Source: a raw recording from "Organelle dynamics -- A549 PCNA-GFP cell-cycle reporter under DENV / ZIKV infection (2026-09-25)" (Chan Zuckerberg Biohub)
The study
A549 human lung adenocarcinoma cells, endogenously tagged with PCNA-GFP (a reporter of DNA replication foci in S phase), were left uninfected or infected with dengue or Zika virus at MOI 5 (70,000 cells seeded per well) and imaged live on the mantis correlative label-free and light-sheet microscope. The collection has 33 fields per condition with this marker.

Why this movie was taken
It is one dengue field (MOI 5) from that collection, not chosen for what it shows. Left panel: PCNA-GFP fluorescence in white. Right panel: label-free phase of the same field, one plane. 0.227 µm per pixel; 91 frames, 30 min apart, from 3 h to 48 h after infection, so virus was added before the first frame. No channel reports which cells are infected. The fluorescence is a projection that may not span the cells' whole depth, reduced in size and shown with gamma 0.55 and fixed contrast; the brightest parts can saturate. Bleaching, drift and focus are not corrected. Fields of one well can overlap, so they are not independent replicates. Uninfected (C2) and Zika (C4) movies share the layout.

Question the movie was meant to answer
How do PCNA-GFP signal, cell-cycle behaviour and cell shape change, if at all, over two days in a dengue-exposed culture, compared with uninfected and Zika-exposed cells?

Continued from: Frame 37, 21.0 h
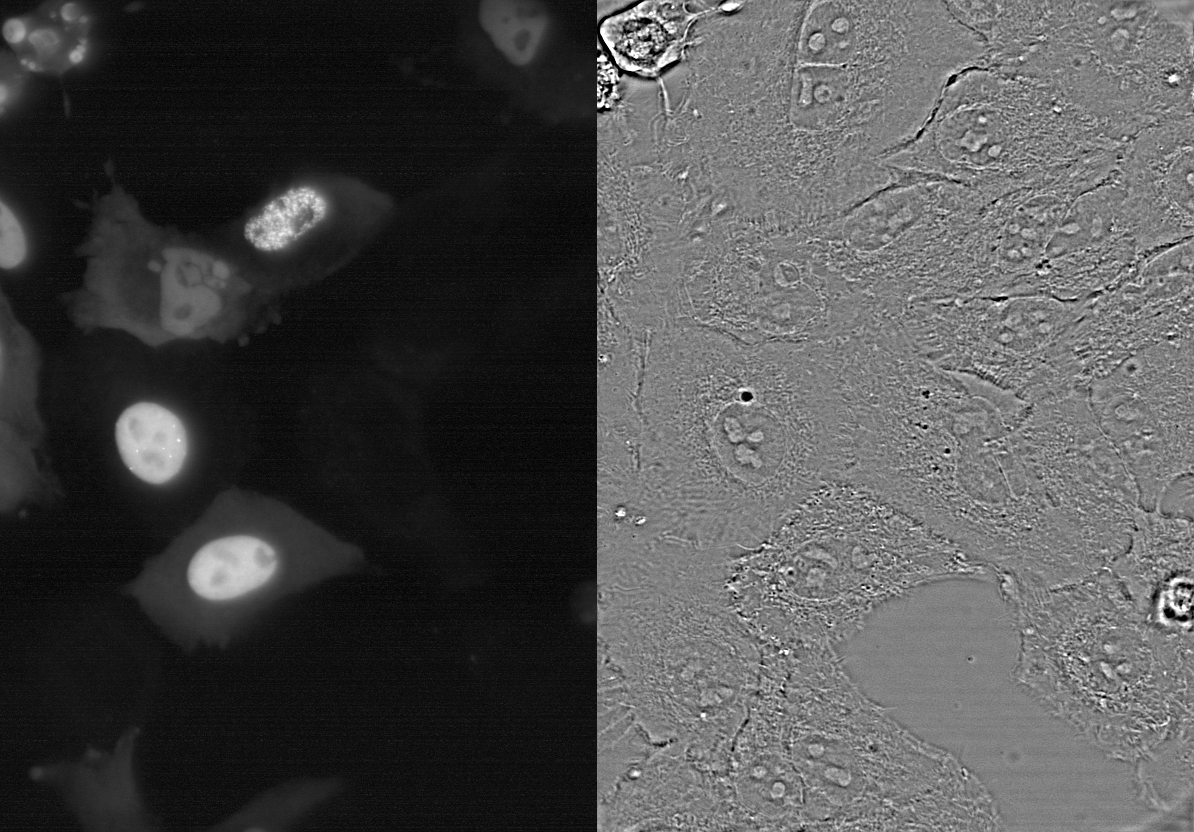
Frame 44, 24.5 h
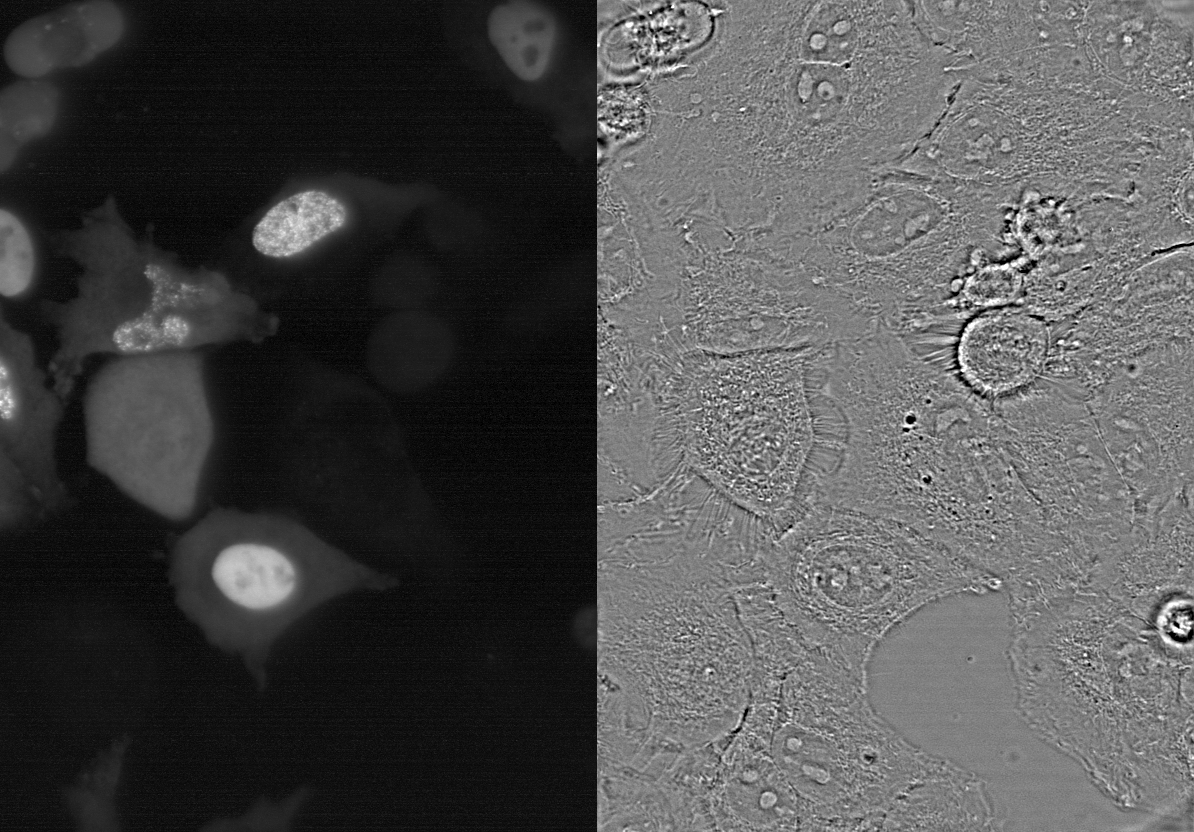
The ruptured newborn finally begins replicating DNA, so nuclear damage has not blocked S entry. PCNA is diffuse in its misshapen nucleus at 24.0 h, then gathers into foci across several lobes by 24.5 h, about 14.5 h after birth and 5 h behind its intact sister, which is still in S. Its leaky nucleus evidently retains enough replication machinery; whether rupture caused the delay is a guess. A cell at the adjacent edge also gains foci by 24.0 h.

The upper of the older sisters enters mitosis: PCNA fills the contracting cell evenly at 24.5 h as retraction fibres appear, giving a G2 of about 3.5 h. The lower, out of S since 18.0 h, still has not divided, so its G2 is unusually long, and infection is only one possible cause.

Nearby, a weakly labelled cell rounds, probably for mitosis, beside two blebbing bodies that may be new daughters or dying cells. At the corner, the PCNA-filled nuclear fragments lose their contrast from 22.0 h as the corpses round up and swell, which fits late apoptosis, when internal compartments break down.

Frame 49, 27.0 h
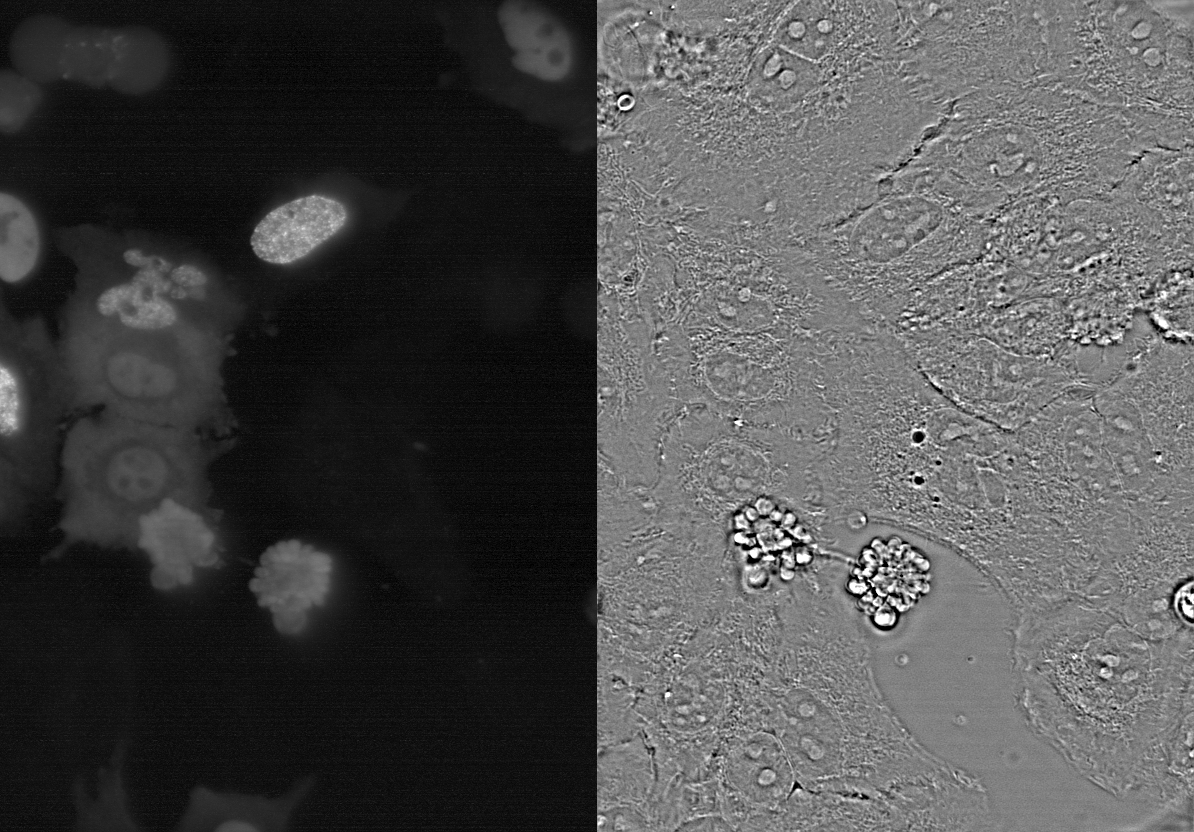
The two older sisters reach opposite outcomes: both divide, but only the upper sister's daughters settle into interphase. Those daughters appear at 25.0 h, respread by 25.5 h, then concentrate PCNA in re-forming nuclei with dark nucleoli.

The lower sister contracts at 25.0 h as PCNA spills from its nucleus, and divides by 25.5 h after a G2 of about 7 h. Its daughters spread by 26.0 h but rebuild little nuclear PCNA contrast. By 27.0 h both have abruptly rounded into densely blebbed balls joined by a thin strand, probably early apoptosis, since mitotic blebbing had subsided. Their shared timing suggests inherited damage; infection is another possible contributor, and recovery remains possible.

The ruptured newborn's S-phase foci now fill more of its lobed nucleus, and its intact sister also remains in S. The blebbing weakly labelled bodies respread by 25.0 h, so they were daughters, and another weakly labelled cell is pinching in two at 25.0 h. These divisions argue against a general mitotic block. The corner corpses meanwhile swell into smooth, fading PCNA-filled blisters around a granular core, the late stage of their death.

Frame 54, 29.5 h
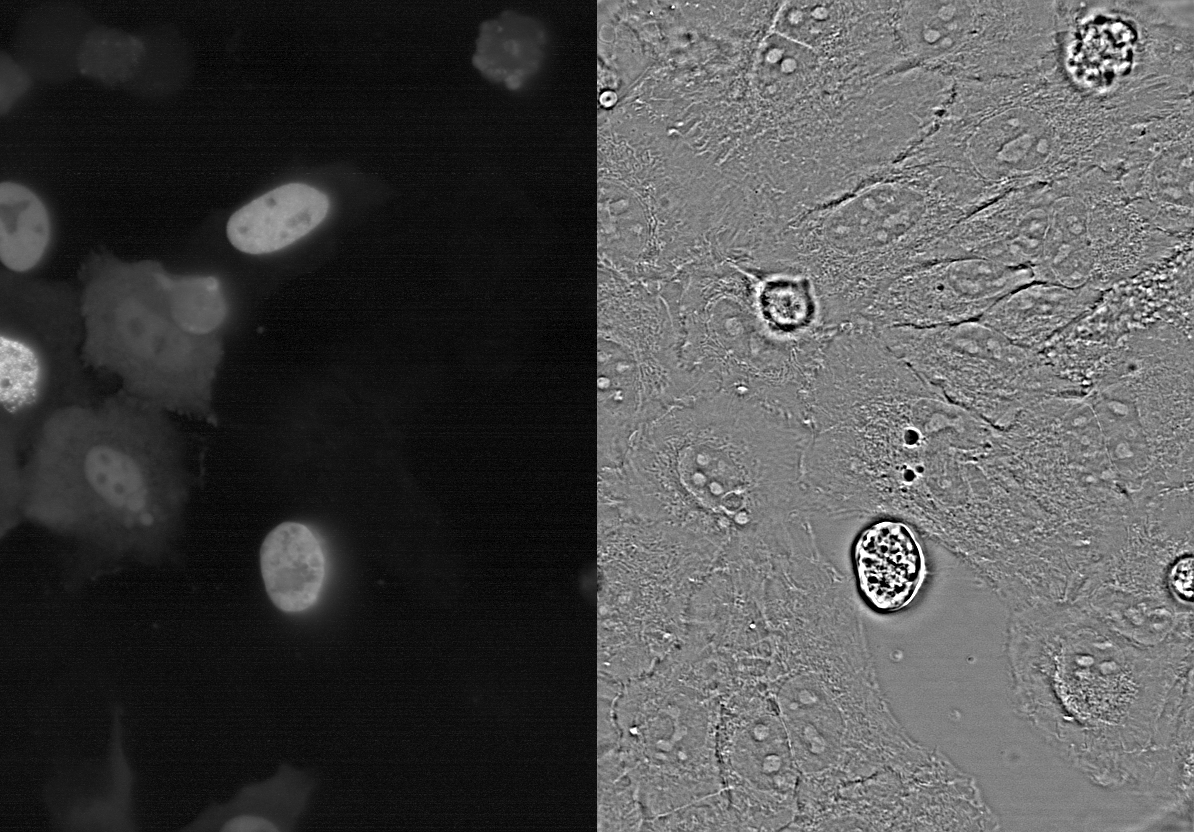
Death now spreads among the PCNA-GFP cells. Between 27.0 and 27.5 h the ruptured newborn contracts into a blebbing mass about 3 h into S, its foci-filled lobes becoming smooth PCNA bodies. By 29.5 h it is a smooth ball with nearly even signal, which fits apoptosis with nuclear fragmentation, then late loss of compartments. Old nuclear damage may have contributed. The edge cell born at about 5.5 h also dies: its nucleus, diffuse for 22 h with no sign of S phase, condenses by 28.0 h and breaks into bodies by 28.5 h. Long G1 or quiescence did not protect it, so death is not tied to replication.

The two blebbing daughters draw together and become one smooth, refractile oval by 29.0 h, making recovery unlikely. An unsevered bridge could have let them fuse, though close packing cannot be excluded. Their retained PCNA argues against full membrane rupture.

The intact newborn finishes S by about 28.5 h, after roughly 9 h, so replication still completes. The surviving sister's upper daughter loses nuclear PCNA contrast, possibly by leakage. In another study, A549 cells fully infected with dengue 2 showed little death at 28 h (PMC3966871), so these deaths need not be viral; infection here is unverified.

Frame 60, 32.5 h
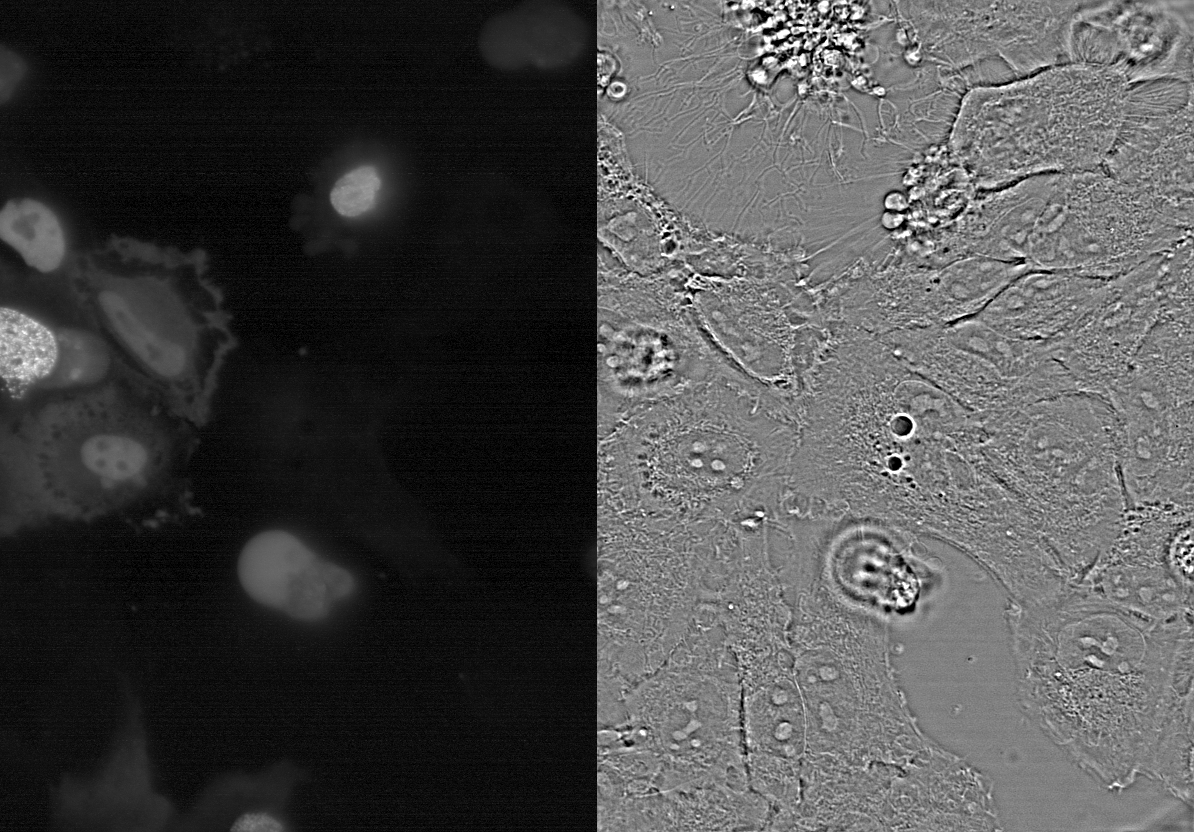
Death continues among the PCNA-GFP cells while earlier corpses decay. Between 32.0 and 32.5 h the intact newborn collapses about 4 h after leaving S: its cytoplasm blebs and its nucleus shrinks to a compact body. PCNA stays concentrated there instead of filling the cell as in mitosis, favouring apoptosis with nuclear condensation, here from G2. Both newborns of the 10.0 h division are now dead, so the nuclear rupture in one does not explain the loss of both.

The paired corpse shows two compartments from 30.5 h, then swells into a smooth blister beside a granular lobe by 32.0 h. This suggests late membrane blistering and weakens my fusion reading. The ruptured newborn's corpse is carried across a living neighbour, so it is barely anchored.

That neighbour, the surviving sister's upper daughter, develops PCNA-free gaps inside a ragged margin; the lower daughter has small round cytoplasmic voids by 32.5 h. Vacuolation or edge retraction could explain these, and neither is specific to dengue.

A weakly labelled cell has retracted by 30.0–30.5 h and never respreads, so is probably dying. The edge cell nevertheless keeps its S-phase foci.

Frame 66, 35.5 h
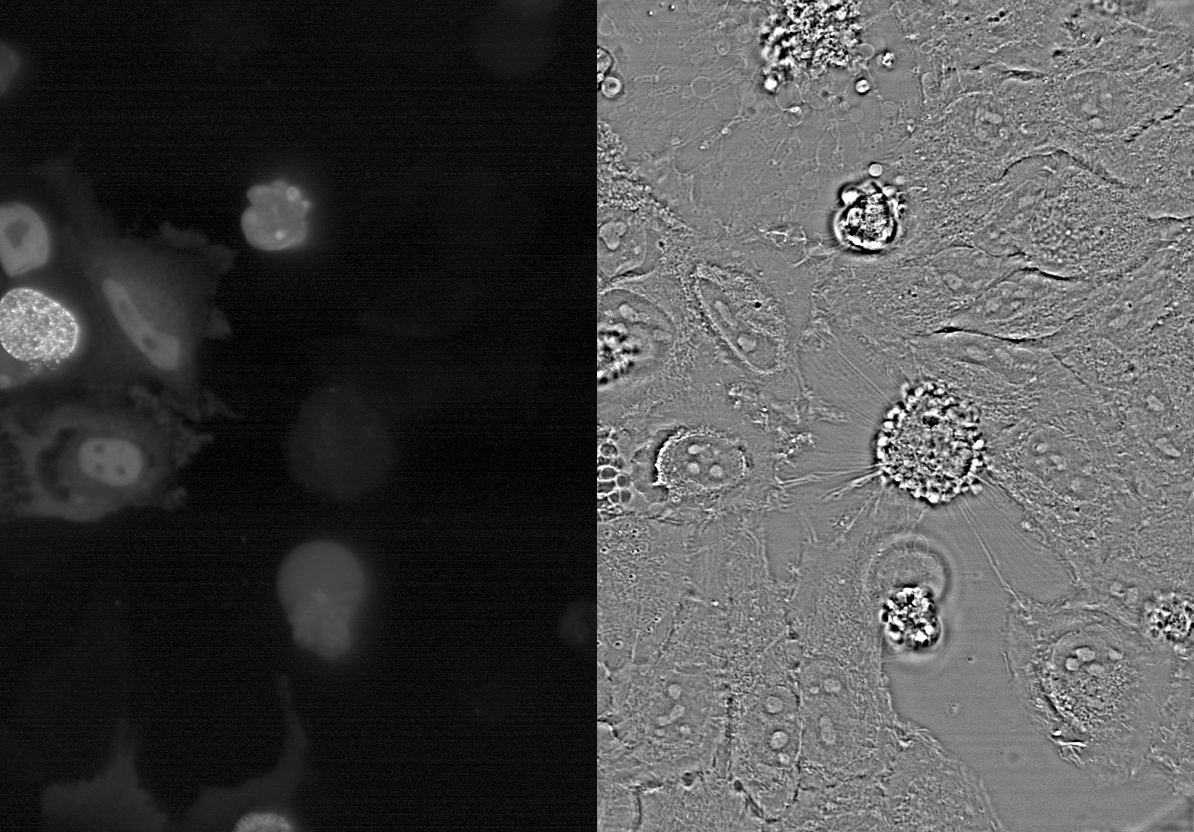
Vacuolation takes over the cytoplasm of the surviving sister's lower daughter. The small PCNA-free voids of 32.5 h enlarge and merge into broad cavities on both sides of the nucleus by 34.5 h, matched by vesicles in phase; by 35.5 h they have already shrunk to a crescent. An adjoining cell at the field's edge fills with similar honeycombed vacuoles, so this is not one cell's accident. The daughter's nucleus stays intact, with sharp nucleoli. Swollen ER or endosomal compartments are plausible sources; Zika causes vacuoles in neural progenitors (PMC7697661), but stress alone can too. The upper daughter's gaps also close by 35.0 h, so its change was reversible.

The intact newborn's apoptosis is now clear: its condensed nucleus breaks into bright bodies at 33.0 h, then PCNA spreads through the shrunken, blebbed cell from 34.5 h.

Among weakly labelled cells, one pinches into two while fairly flat at 33.0 h, and both halves respread by 33.5 h, probably a division. Another rounds abruptly by 35.5 h, densely blebbed on retraction fibres; mitosis and death are both possible. The edge cell remains in S after about 11.5 h.

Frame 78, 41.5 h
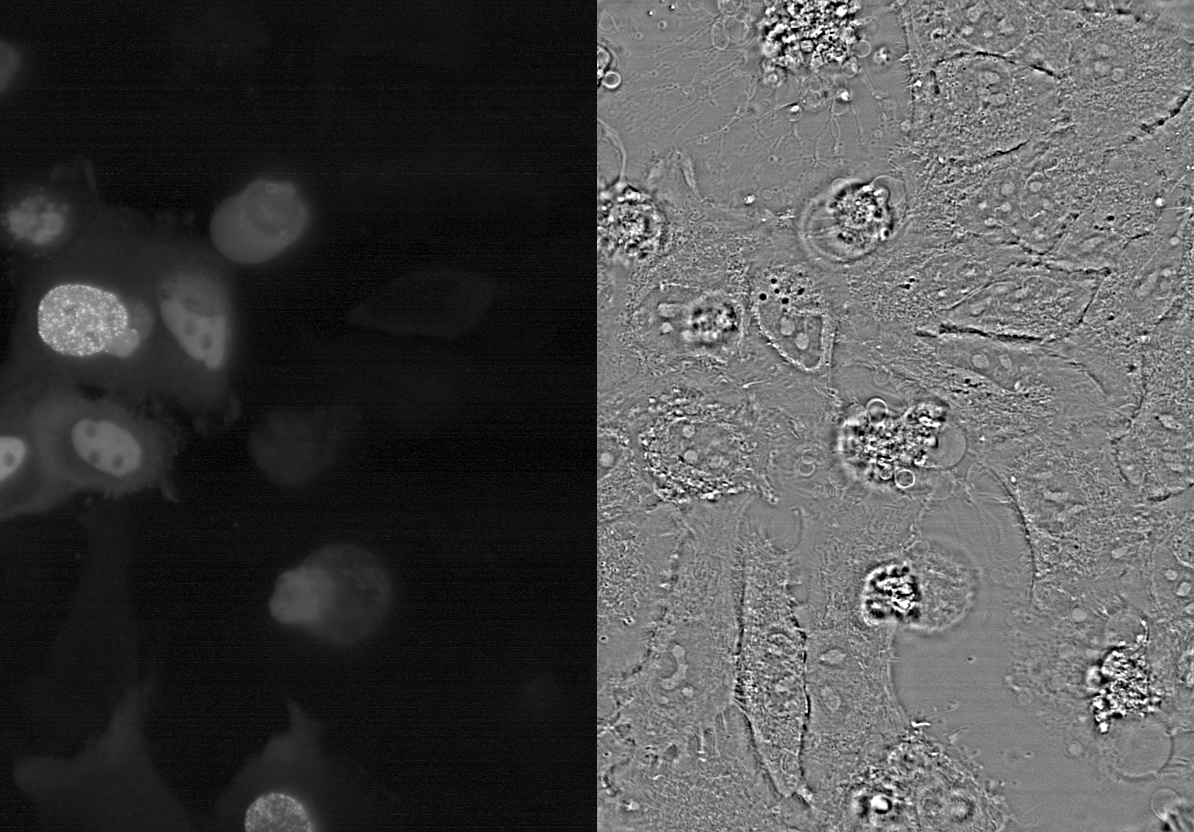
The edge cell stops replicating and then restarts without dividing. After about 14.5 h in S its PCNA foci are still abundant at 38.5 h, but they are nearly gone by 39.0 h, and at 39.5–40.5 h PCNA is even and bright around sharp nucleoli, which argues against lost focus. By 41.5 h foci fill the same nucleus again. Few large late-S clusters were seen beforehand, so a checkpoint pause with PCNA unloading is plausible; a second round without mitosis, or repair foci, could also fit. From 38.0 h the nucleus carries a smooth PCNA-filled bleb, separate from a corpse that drifts past it, suggesting a weakened envelope.

Death widens to both labelled and weakly labelled cells. The diffuse labelled cell above it condenses its nucleus to a crescent by 37.5 h and fragments it by 38.0 h, typical of apoptosis. The cell that rounded at 35.5 h never divides and decays into a blistered mass, so it was dying, and a large spread cell collapses by 38.0 h. Another weakly labelled cell rounds smoothly at 36.0 h and respreads by 36.5 h, probably a division.

The lower daughter's cavities close by 36.5 h, and a weakly labelled cell that turns foamy with vacuoles at 37.0–39.5 h clears by 40.5 h, so vacuolation was reversible and not a commitment to death. Infection remains unverified.

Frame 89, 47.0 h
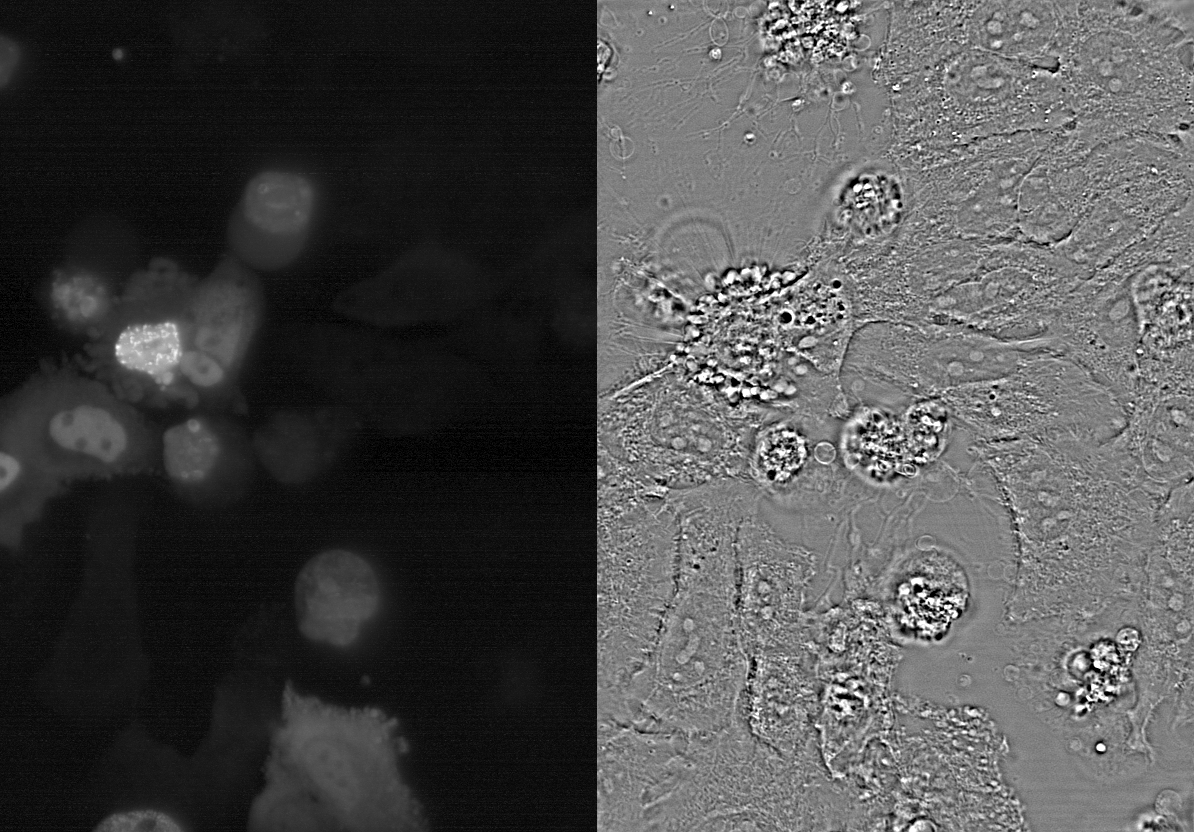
The edge cell that had resumed forming PCNA foci loses them a second time and then dies. Its foci coarsen through 46.0 h, largely disperse into even PCNA by 46.5 h, and by 47.0 h the cell contracts on retraction fibres with dense blebbing, its nucleus shrunken, angular and packed with bright PCNA. Mitosis would spread PCNA through the cell, so early apoptosis fits better. Its nuclear bleb, without foci of its own, stays attached until at least 44.0 h, while a separate corpse slides beneath it and moves off by 47.0 h.

The upper daughter's nucleus appears to split: by 44.0 h a small PCNA-filled lobe lies beside the main body, and it soon shows its own nucleolus-like gaps while the larger part dims. Nuclear herniation or fission fits, though a second nucleus sliding out from below cannot be excluded.

The lower-edge cell completes its cycle. Its foci last to 44.0 h, give way to smooth PCNA by 44.5 h, and at 46.0 h it is rounded with a dark bar, probably the metaphase plate, across its PCNA. Two blebbing bodies follow at 46.5 h, so G2 took under 2 h. A weakly labelled cell rounds by 42.5 h, stays so to 44.0 h, then respreads, probably after division. Even late, replication, mitosis and death coexist; infection remains unverified.

